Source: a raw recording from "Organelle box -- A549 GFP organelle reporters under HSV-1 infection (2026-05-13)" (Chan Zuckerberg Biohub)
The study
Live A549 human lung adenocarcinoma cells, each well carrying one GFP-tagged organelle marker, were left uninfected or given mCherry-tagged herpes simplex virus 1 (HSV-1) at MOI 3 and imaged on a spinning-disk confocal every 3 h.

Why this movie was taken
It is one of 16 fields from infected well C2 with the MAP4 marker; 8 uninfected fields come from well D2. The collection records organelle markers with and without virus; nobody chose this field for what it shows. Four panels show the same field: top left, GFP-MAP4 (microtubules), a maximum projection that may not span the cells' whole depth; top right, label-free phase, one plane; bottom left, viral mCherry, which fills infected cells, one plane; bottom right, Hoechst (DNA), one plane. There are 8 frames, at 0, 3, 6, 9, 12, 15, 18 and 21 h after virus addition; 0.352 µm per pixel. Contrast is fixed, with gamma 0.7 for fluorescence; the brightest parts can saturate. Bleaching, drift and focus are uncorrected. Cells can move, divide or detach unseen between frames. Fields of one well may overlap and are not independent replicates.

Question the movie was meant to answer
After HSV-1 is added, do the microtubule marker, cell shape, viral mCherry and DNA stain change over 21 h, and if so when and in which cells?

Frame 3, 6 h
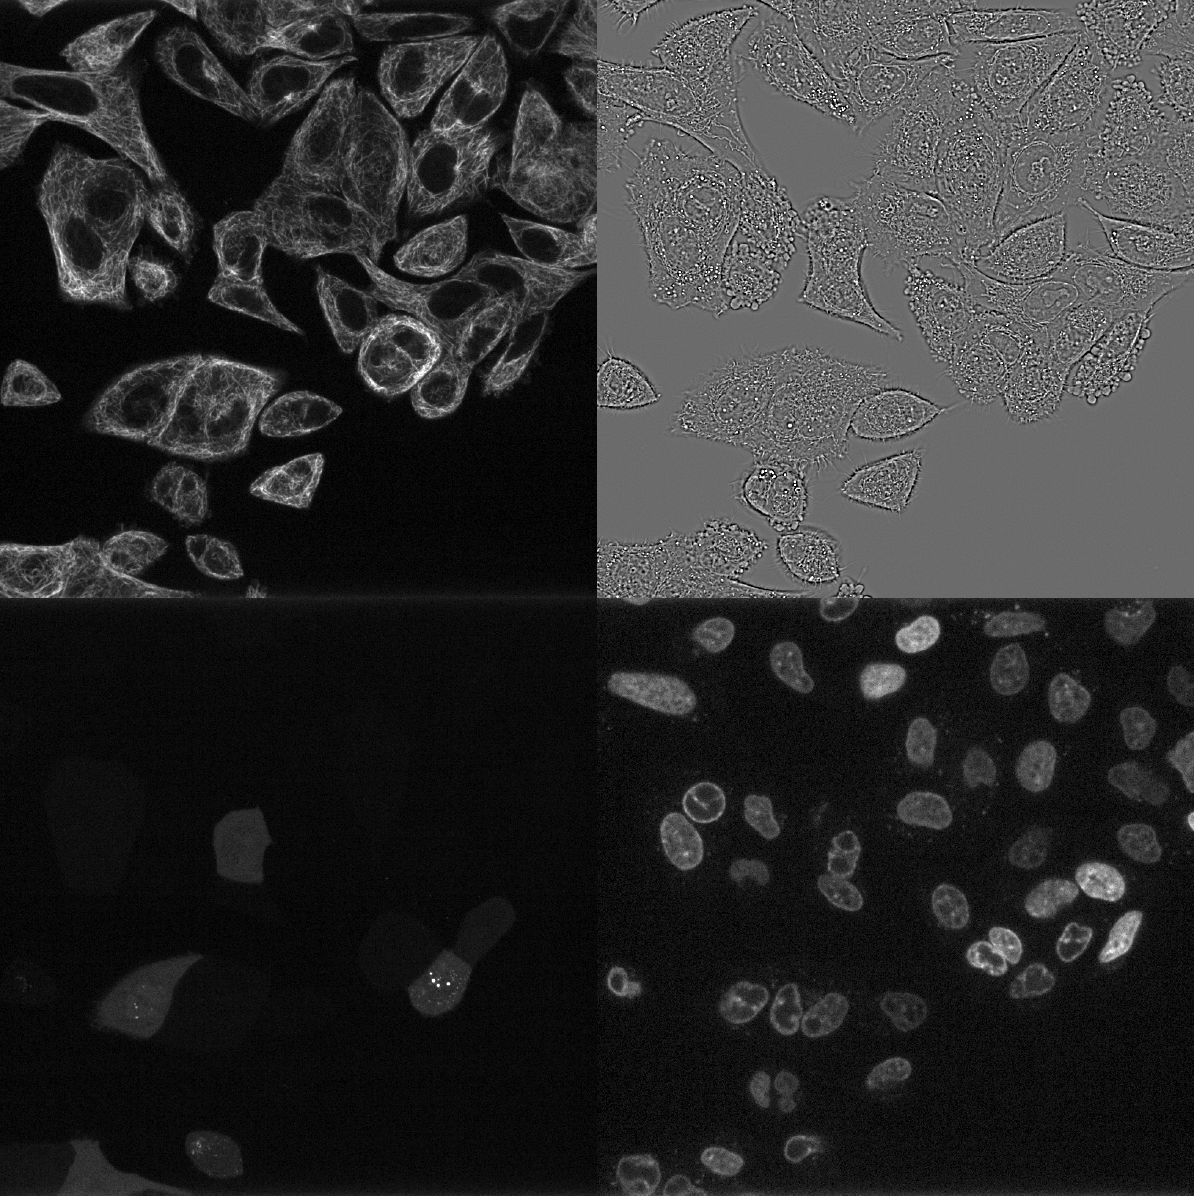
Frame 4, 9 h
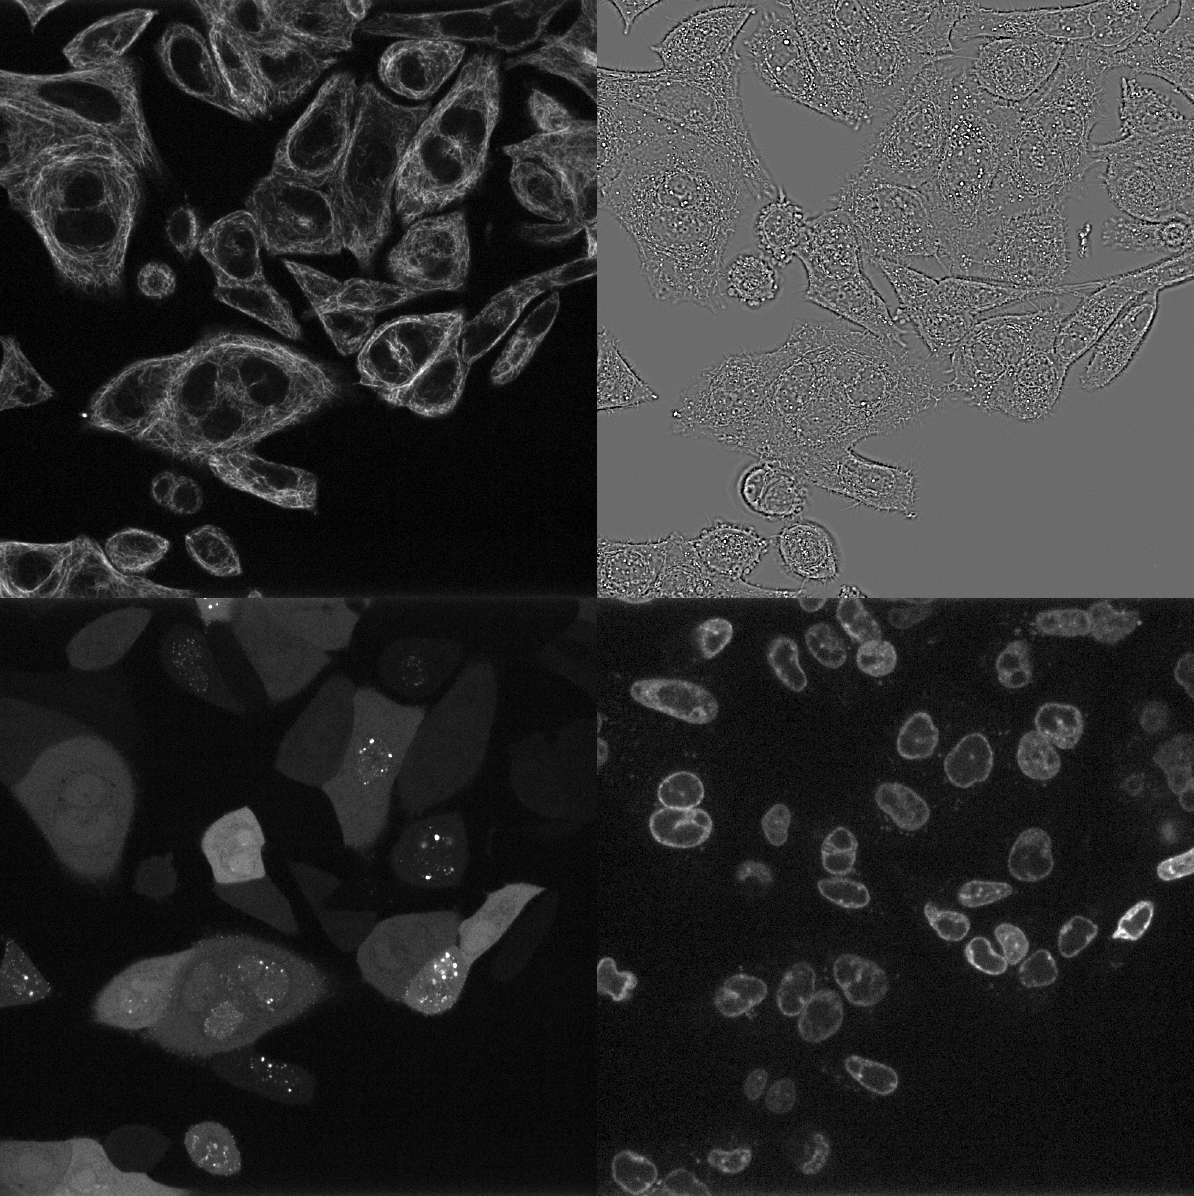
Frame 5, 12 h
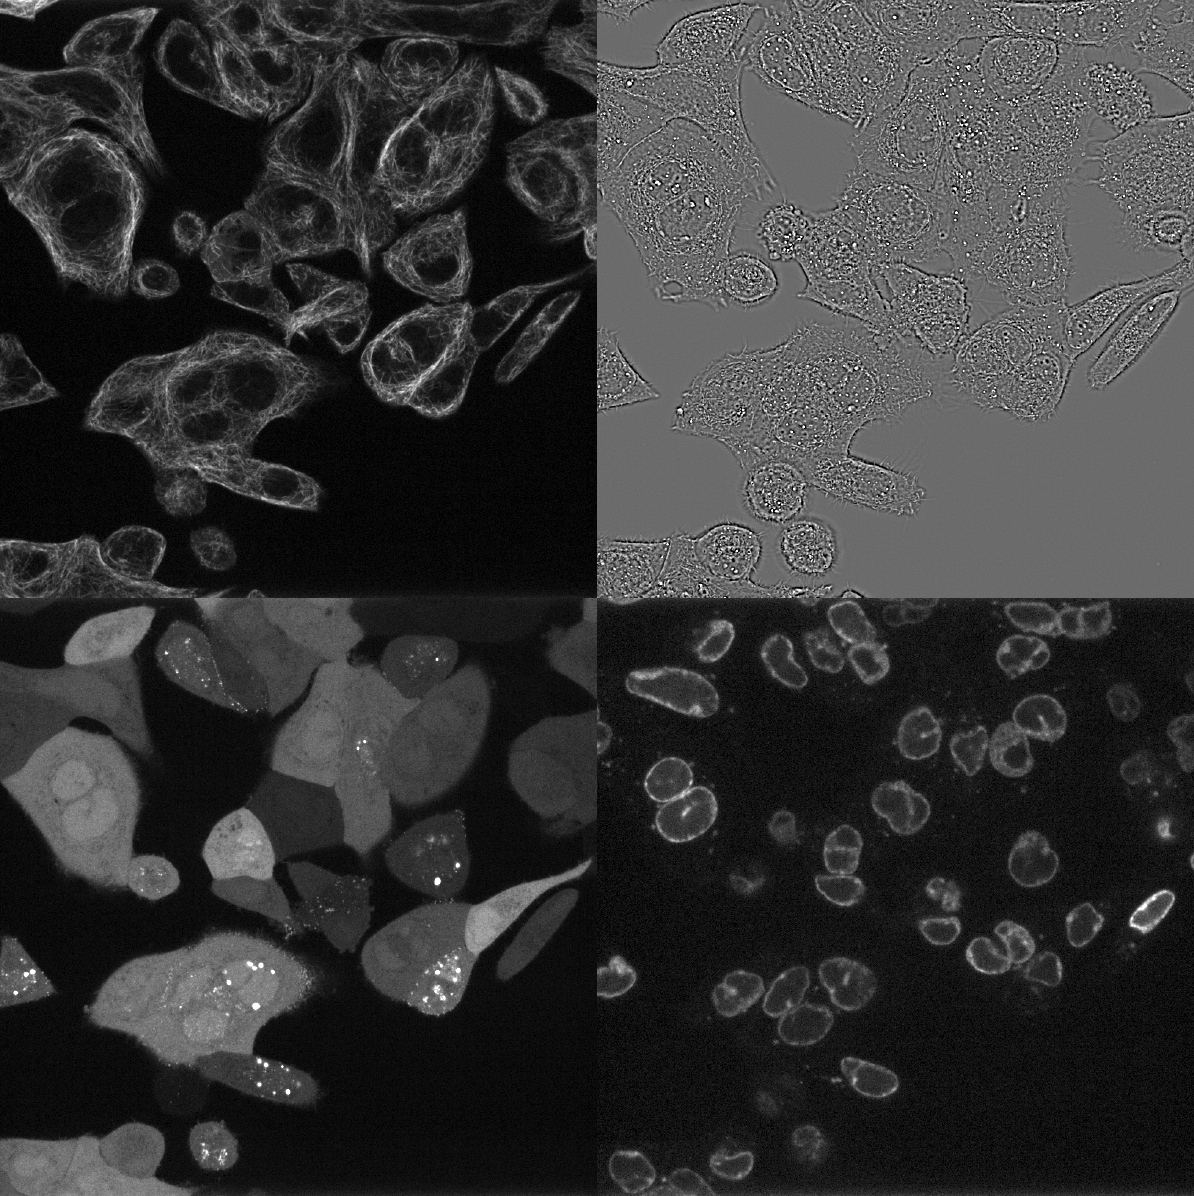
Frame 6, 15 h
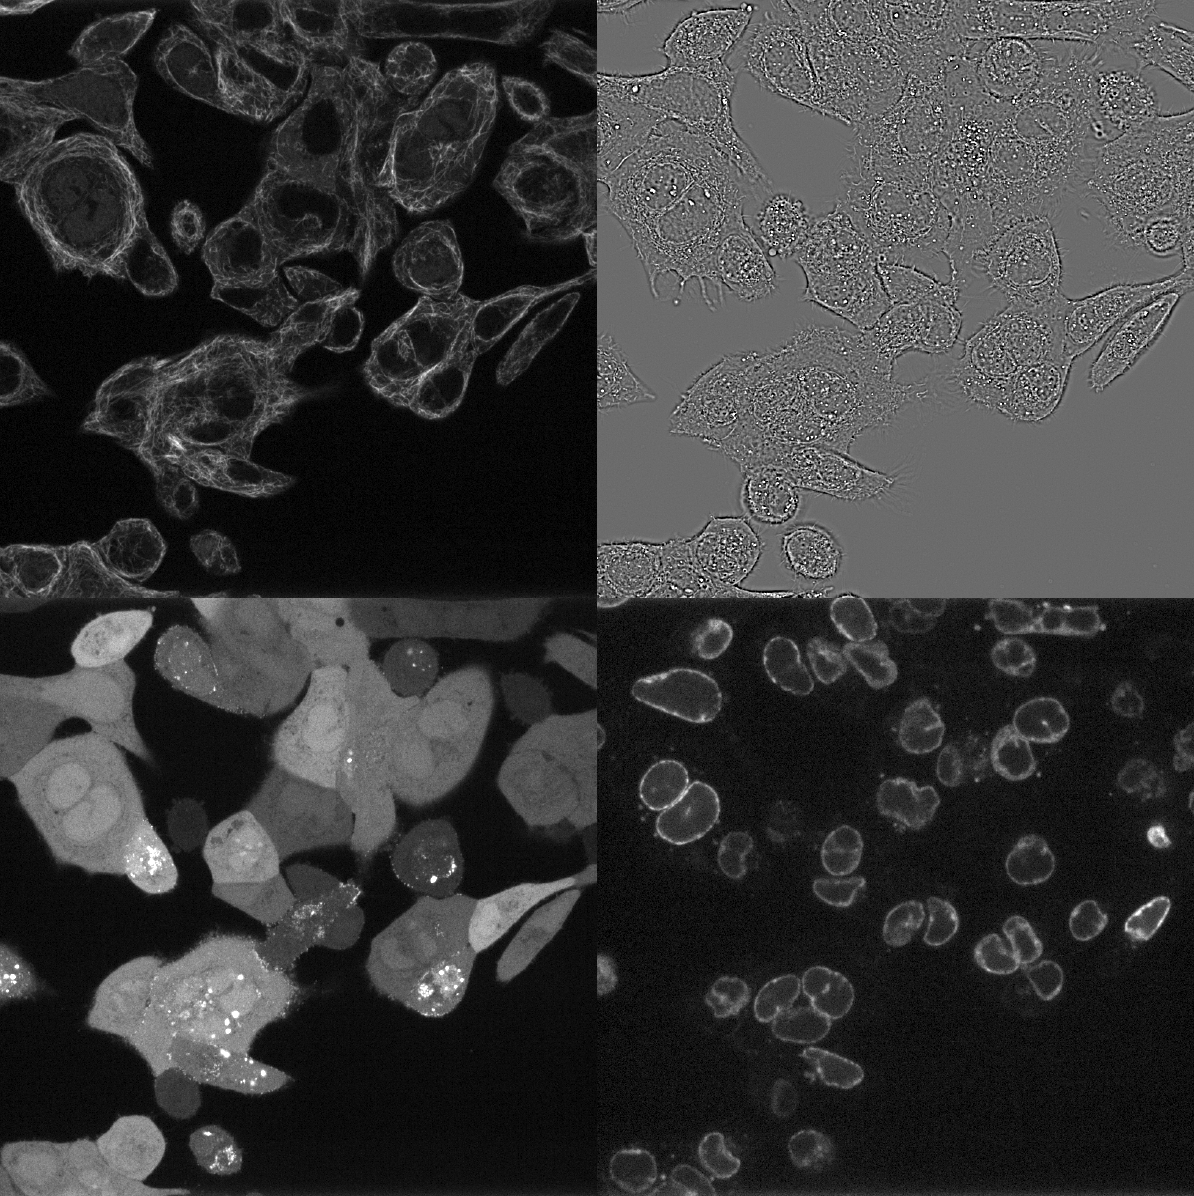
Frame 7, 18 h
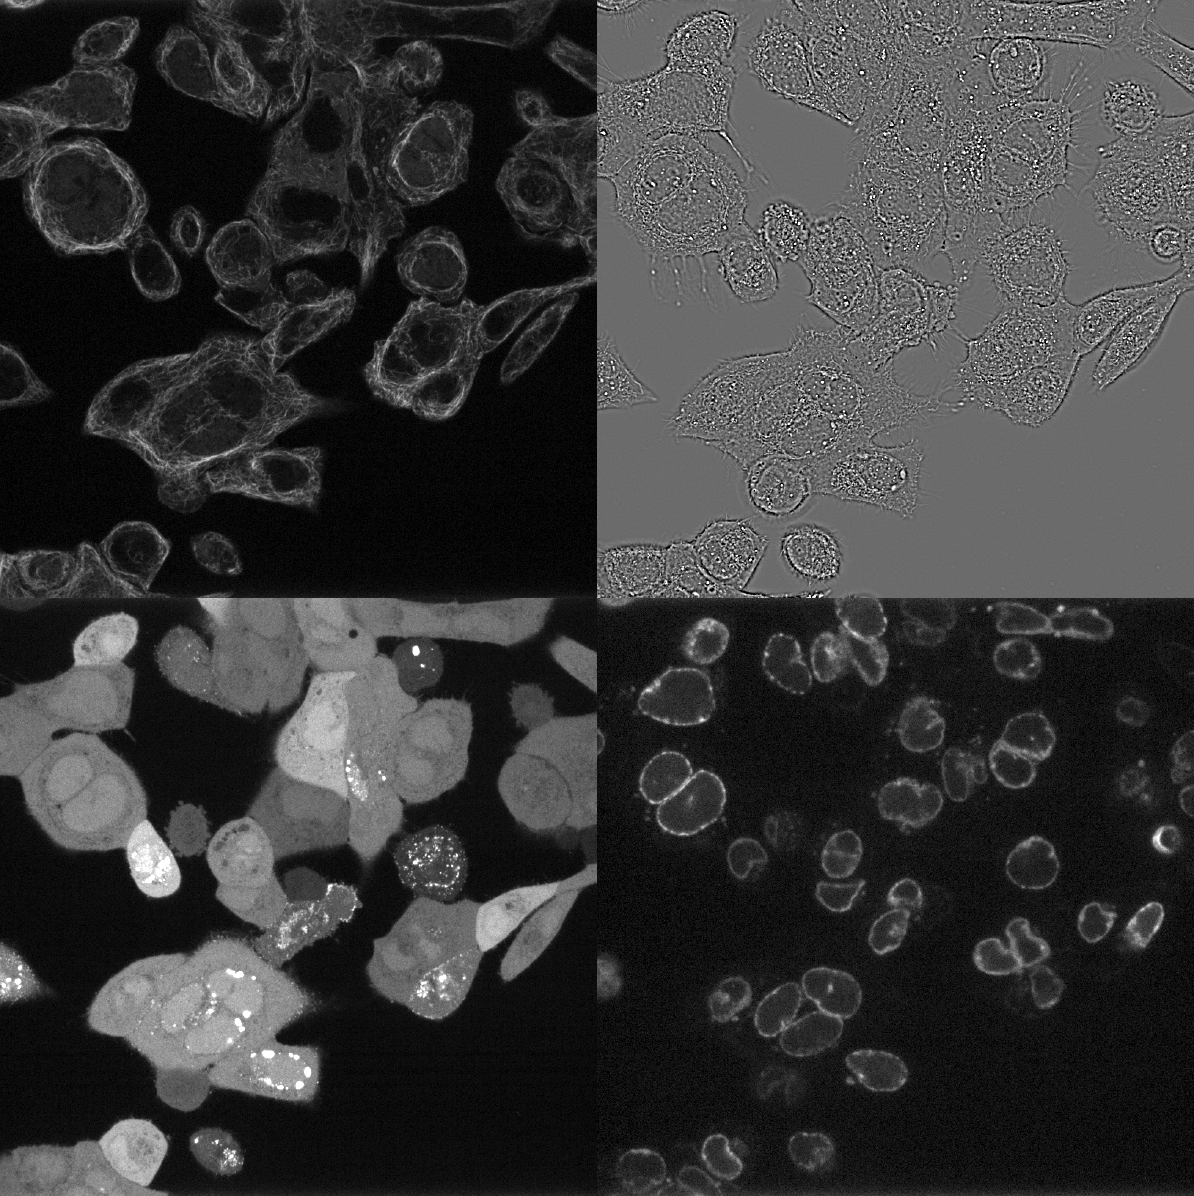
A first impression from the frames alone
Viral mCherry takes two uncoupled forms: puncta-rich cells with little diffuse signal, and diffuse cells with few or no puncta. Seen: by 9 h several cells carry bright puncta over very little diffuse mCherry, while the binucleate cell becomes strongly diffuse and stays almost free of puncta to 21 h. A single infection timeline should give a graded series, with puncta appearing once the diffuse pool is large; dim cells with early puncta break that order. Inference: the stock may hold more than one genotype or a cleaved tag, some cells may be blocked in assembly or egress, or host state may choose the outcome. If mCherry is a free reporter, as 'fills infected cells' could imply, the puncta need another explanation, such as acid-stable mCherry in lysosomes, though the first ones overlie nuclei.

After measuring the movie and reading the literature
Viral red dots and haze separate in some cells
In cells infected with a red-tagged herpesvirus, a few make bright red dots with hardly any red haze while many fill with haze and show no detected dots, possibly because the virus stock carries two different red labels, although on average dots are commoner in hazier cells until about 15 hours.

The first reader's extremes are real, but its word 'uncoupled' is too strong. In this field some cells carry bright puncta while almost dark, others become strongly diffuse and stay smooth, and many show both. The rounded middle-right cell had seven nuclear puncta at 9 h at a diffuse level of 0.04; the binucleate cell reached 0.41 with none detected. The clearest case is one cell in field C_2_15, full of puncta at about one tenth of the typical diffuse level at 21 h. Similar cells occur in all four infected fields viewed, all from one well. No uninfected nucleus met the punctate criterion (0/273 and 0/235).

The evidence against independence comes from the population. Puncta were commoner in the brighter half of nuclei at 9 h (23/66 v 7/63) and 15 h (32/70 v 17/69). At 21 h they were not (27/67 v 24/63), but the detector loses dim spots in bright cells, and a fixed-amplitude test still leaned positive (OR 2.2, p=0.08). Punctate nuclei with diffuse signal below 0.05 were few: 5/30 at 9 h and 2/51 at 21 h. Punctate nuclei were also larger at four of six times.

The evidence for separation comes mainly from persistence. Of 40 tracked nuclei that never showed puncta, 36 passed the median diffuse level at which others first did, and 4 of 29 diffuse, spot-free nuclei at 12 h later became punctate. At 9-21 h, 59-68% of mCherry-positive nuclei had no spot; pasted-in puncta were recovered in 67-88% of such nuclei, so most, not all, are probably true negatives in this plane. About 70% of bright, spot-free nuclei had rim-shifted chromatin beyond the uninfected 90th percentile, so most are not simply early.

In two of three dim cells followed, puncta were mainly inside the nucleus first and later at the rim and beyond; in the third, rim puncta were there from the start. This resembles VP26-labelled capsids, but the record does not name the tag, so identity is inferred. A stock with a structural fusion and a free mCherry is my leading explanation at about 0.45; unequal dose per cell could explain the residual link, untested. A cleaved or dual reporter, or cell-dependent assembly, remains open.

A pseudorabies system deliberately combining a VP26 fusion and a cell-filling red reporter shows this pair of patterns, and instability of herpesvirus fluorescent inserts is documented. What remains is a practical caution for this dataset: mCherry intensity and puncta should be scored separately, and the tag and stock checked before either is interpreted.

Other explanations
1. One genotype with both free and fused mCherry, or a cleaved fusion, with cell-dependent output (about 0.2). For: many cells show both; the positive link to 15 h. Against: the extremes, notably one cell with almost no diffuse form.

2. One capsid-tagged genotype; host state or an assembly block leaves the fusion diffuse in some cells (about 0.2). For: punctate nuclei are larger at four of six times, and puncta are commoner in brighter nuclei at 9-15 h. Against: about 70% of bright no-spot nuclei are remodelled; faint diffuse signal in two cells at 3 h, early for a late capsid gene; a cloned GFP-VP26 strain gave nuclear aggregates in 70% of nuclei by 10 h, though in Vero cells.

3. One timeline with puncta simply later (about 0.05). For: the positive link to 15 h. Against: 4/29 conversions, and puncta in very dim cells.

4. Lysosomal acid-stable mCherry or autofluorescence for the first puncta (about 0.03). Against: they lie in or over nuclei, and 0/273 uninfected nuclei were punctate. Late peripheral puncta could still be lysosomal.

5. Focal plane or detection limit as the whole cause (about 0.05). The injection test implies 12-33% of nuclei with five typical puncta would be missed, against 59-68% no-spot nuclei at 9-21 h. It cannot exclude fewer or dimmer puncta, or puncta outside the single plane.

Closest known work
PMC3116869 (opened). Nearest. Pseudorabies VP26-mRFP gives nuclear then cytoplasmic red puncta; a second recombinant fills cells with dTomato; the two were combined on purpose. Same: both patterns, and cells with capsid puncta plus a fill. Different: engineered two-virus system, another virus, neurons. Left as new: only the unplanned appearance of both patterns in one nominally single mCherry HSV-1 dataset.

PMC3432071 (opened). Tagged HSV-1 VP26: nuclear capsids, aggregates, cytoplasmic particles; aggregates depend on tag, cell type and time. Same: the puncta. Different: cloned virus, Vero cells; no persistent diffuse-only class in the passages read.

PMC5977239 (opened). VP26-mNeonGreen HSV-2; says earlier tagged constructs reverted to non-fluorescent virus; shows puncta and occasional whole-cell fluorescence. No two-class analysis seen.

PMC4664988 (opened). Review: fluorescent inserts in alphaherpesviruses recombine, rearrange and revert. General mechanism only.

PMC9241892 (opened). mRFP-VP26 HSV-1 and superinfection exclusion; stocks checked by plaque fluorescence.

PMC12716837 (not opened, abstract only). eYFP-VP26 / gM-mCherry HSV-1.

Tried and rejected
First spot detector (threshold proportional to diffuse level) called about 90% of late nuclei punctate from photon noise; replaced by a noise-calibrated z-score. My earlier statement that puncta and diffuse level are unrelated at 18-21 h is withdrawn: it held with the z-score but was helped by missed dim spots in bright cells. Input-virion spots at 0 h: 9, 5, 10, 5 infected v 2, 4 uninfected; too few. Hoechst under inner puncta: ratio 0.72-1.41, no consistent sign. Limits: only nuclei were scored, so cells with purely cytoplasmic puncta count as negative; some nuclei are merged or split; multinucleate cells contribute several nuclei, so p-values are optimistic; 64 tracks only. Display: mCherry is one plane, so no projection or averaging is involved; downsizing, gamma and video compression can blur or clip puncta but would not create them in infected nuclei alone; the single plane can hide puncta.

